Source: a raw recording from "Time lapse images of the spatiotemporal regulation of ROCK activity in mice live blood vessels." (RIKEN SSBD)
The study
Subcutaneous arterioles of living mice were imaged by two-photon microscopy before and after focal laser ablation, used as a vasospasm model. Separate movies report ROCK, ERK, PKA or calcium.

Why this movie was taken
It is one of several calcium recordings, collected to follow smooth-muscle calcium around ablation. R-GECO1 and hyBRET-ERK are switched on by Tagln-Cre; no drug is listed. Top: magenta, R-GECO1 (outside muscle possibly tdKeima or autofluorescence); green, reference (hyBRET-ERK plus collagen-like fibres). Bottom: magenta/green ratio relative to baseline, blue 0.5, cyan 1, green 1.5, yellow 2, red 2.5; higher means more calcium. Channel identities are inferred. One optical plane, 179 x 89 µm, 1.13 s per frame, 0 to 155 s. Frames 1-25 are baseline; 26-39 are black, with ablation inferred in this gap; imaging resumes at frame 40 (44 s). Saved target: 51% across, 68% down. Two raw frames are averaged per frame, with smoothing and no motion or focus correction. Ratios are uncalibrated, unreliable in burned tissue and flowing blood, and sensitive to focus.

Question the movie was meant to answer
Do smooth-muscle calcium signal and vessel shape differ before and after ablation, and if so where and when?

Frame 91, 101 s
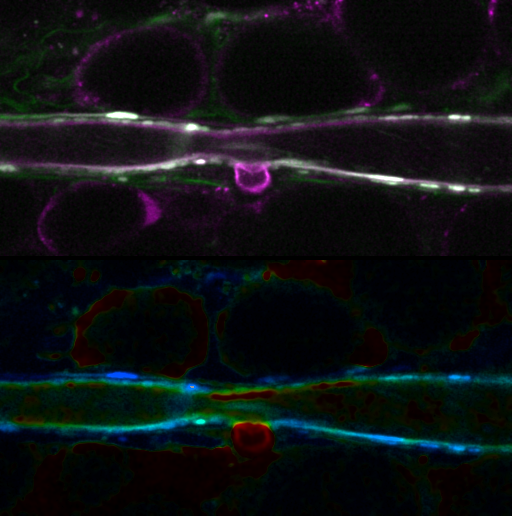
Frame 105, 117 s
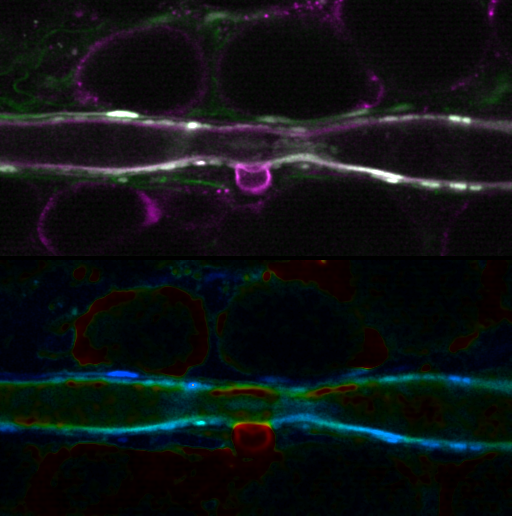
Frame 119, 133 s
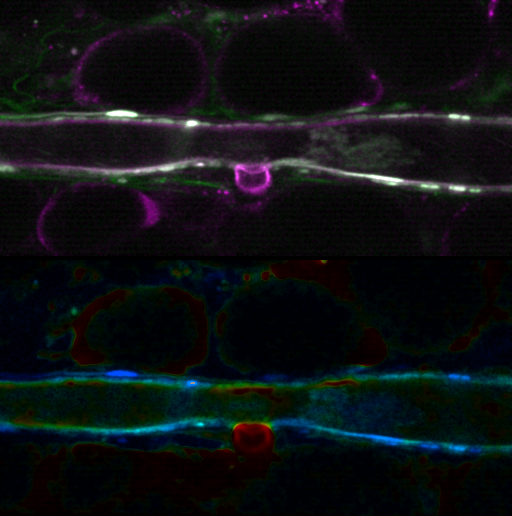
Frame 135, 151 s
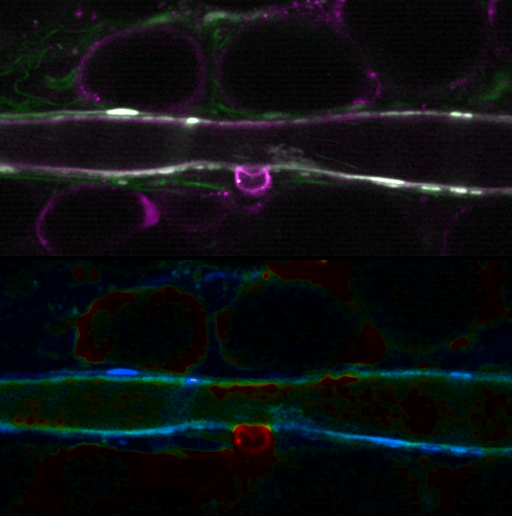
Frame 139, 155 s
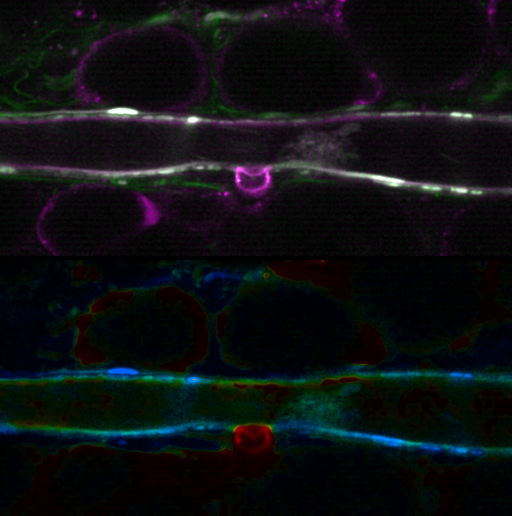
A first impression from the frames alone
The downstream vessel narrows and reopens within seconds of the lumen being spanned, without an R-GECO1 rise. Frames: at 116-120 s and again at 139-144 s the downstream walls move in together, by up to several micrometres near the mass and about 2-3 µm farther along, then recover. The upstream flank holds or widens. Muscle ratio stays near or below 1. Inference: calibre follows lost and restored transmural pressure, so the wall acts as a pressure gauge. Part of what looks like vasospasm in this model could therefore be recoil below a plug. Some spanning masses cause no narrowing, so leakage or non-muscle-calcium contraction (ROCK sensitization, platelet mediators) remains possible.

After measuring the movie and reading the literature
Artery narrows below a plug, reopens within seconds
In one laser-injured arteriole of a living mouse, the stretch beyond a loose clump in the channel narrowed by about a tenth to a sixth and sprang back within seconds three times, while the stretch before it did not narrow, which fits a brief loss of pressure although pressure was never measured.

Pressure, flow and the effect of drugs were not tested in this film, so the cause below is inferred. One vessel carries the finding.

A laser spot injures the wall of a subcutaneous arteriole. After the main spasm relaxes, loose fluorescent material collects in the lumen just past the burn.

Seen. The vessel beyond this material narrows and reopens in three clear dips: 25.3 to 21.1 um, 25.5 to 22.7 um and 24.8 to 22.3 um far downstream, each reversing in about 1-3 frames. Noise is under 0.2 um, a second measurement agrees, both walls move and the surrounding fat stays still. Neither single-plane imaging nor two-frame averaging readily produces this. Upstream narrows in none of the three and widens by only 0.2-0.3 um.

The link to the mass is partial. Both clear new spannings start a dip. Yet the far segment is narrowed in only 11 of 20 frames where the mass spans the lumen, and in 3 of 24 where it does not. The third dip is deepest after the mass leaves.

Muscle calcium does not clearly drive the dips. Edge-based R-GECO1 ratio is slightly lower or unchanged at the first two and slightly higher at the third. Rises of a few percent occur just before the second and third, so the first reader's 'without a rise' holds cleanly for the first and largest dip only. An earlier impression that calcium falls with calibre did not survive the second measurement.

Inferred. Passive recoil after pressure loss below a leaky plug fits best (about 0.7). The nearest result I opened is textbook: arteriole diameter follows a pressure step passively before muscle responds (PMC8339585). What is left as new is an in vivo case below an intermittent mass with calcium in view. Fast contraction is possible in principle (PMC9481242), though similar-sized vasomotion elsewhere came with large calcium oscillations (PMC4188025).

The same vessel offers a larger hint. At frames 61-67 the upstream part is open, while the far segment is still about 8 um wide with calcium ratio already near baseline; it then opens to 19 um with ratio 0.97-1.03. Pressure return would explain this, but so would contraction outlasting calcium, as ROCK sensitisation predicts, and in the mid segment the ratio does fall.

Other movies: 0 of 3 show a plug-linked dip and none viewed shows such a plug; 1a has a local dip without one. 8b opens abruptly as cells enter, which is suggestive only.

The source paper was not found. The practical point is a caution: in at least one vessel here, calibre changes need not report contraction.

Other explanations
(1) Calcium-driven contraction, about 0.1. For: constriction can reach 25% of peak in 0.6 s (PMC9481242), so onset speed does not exclude it; ratio rises of a few percent at frames 123-124 and 128 precede or accompany E2 and E3. Against: none precedes E1, the largest dip, clearly (pooled +1%; edge-based far flat); in ear arterioles 5-6 um vasomotion came with large calcium oscillations (PMC4188025). Sensor speed and 1.13 s sampling could hide a brief transient.
(2) Calcium-independent contraction (ROCK sensitisation, platelet mediators carried downstream), about 0.12. For: invisible to the ratio; also could explain the narrow segment with baseline calcium at frames 61-67. Against: recovery in 1-3 frames; E1 is stronger at x=500 than x=420.
(3) Throat contraction first, pinching the mass into a plug: about 0.2 as a contributor; order cannot be resolved at 1.13 s. Distal narrowing would still be passive.
(4) Pressure fall from outside the field, about 0.05: E3, with no plug in the throat, allows it; upstream not narrowing argues against.
(5) Focus, drift or tracking, below 0.03: fat still, two measurements agree. Shares overlap because (3) is a contributor.

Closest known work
Nearest: PMC8339585 (opened in passages), review of myogenic tone: a pressure step passively changes arteriole diameter before muscle responds. Same: passive calibre change within seconds. Differs: cannulated vessel ex vivo, imposed rise in pressure, no thrombus. Left as new: only an in vivo instance below an intermittent intraluminal mass, with muscle calcium in the same frames.
PMC10771506 (opened): laser-injury clots in mice, embolisation and computed pressure loads; passages read do not treat downstream wall calibre.
PMC4188025 (opened): smooth-muscle calcium and diameter in ear arterioles, calcium peak about 0.3 s before fastest constriction; active vasomotion, no injury.
PMC9481242 (opened): optogenetic brain arteriole constriction, sub-second onset.
PMC12941644 (opened): review of arteriolar collapse when tone exceeds pressure; no imaging.
Ten limited title and abstract searches gave no closer match.

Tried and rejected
Streak counts as flow: 0-1 downstream in frames 104-107, but baseline is also mostly 0-3, so uninformative. Template tracking downstream before about frame 72 fails; replaced by edge thresholds. Stroma and fat red/green as a gain control was too noisy, 10-20%. The template-based pooled ratio suggested calcium falling with calibre (1.06 -> 0.95, r=0.74 one frame after diameter); the edge-based measure shows only -0.02 to -0.03 in E1 and no fall in E3, so a calcium fall is not claimed. Lag between near and far is 0 frames with a skew to +1: no propagation speed. Edge thresholds gave zeros at some sites in 8b and 1a. A check failed and a check stopped part-way; both were rerun.
Processing: only one plane was filmed, so a change out of plane or a span seen in one slice cannot be excluded; averaging two raw frames can blur or double a moving wall within a frame but cannot make a 4 um shift lasting 3-4 frames on both walls; fixed contrast, smoothing and saturation (2-9% of wall pixels in the edge bands at frames 100-132) affect ratios of a few percent, not the diameters.

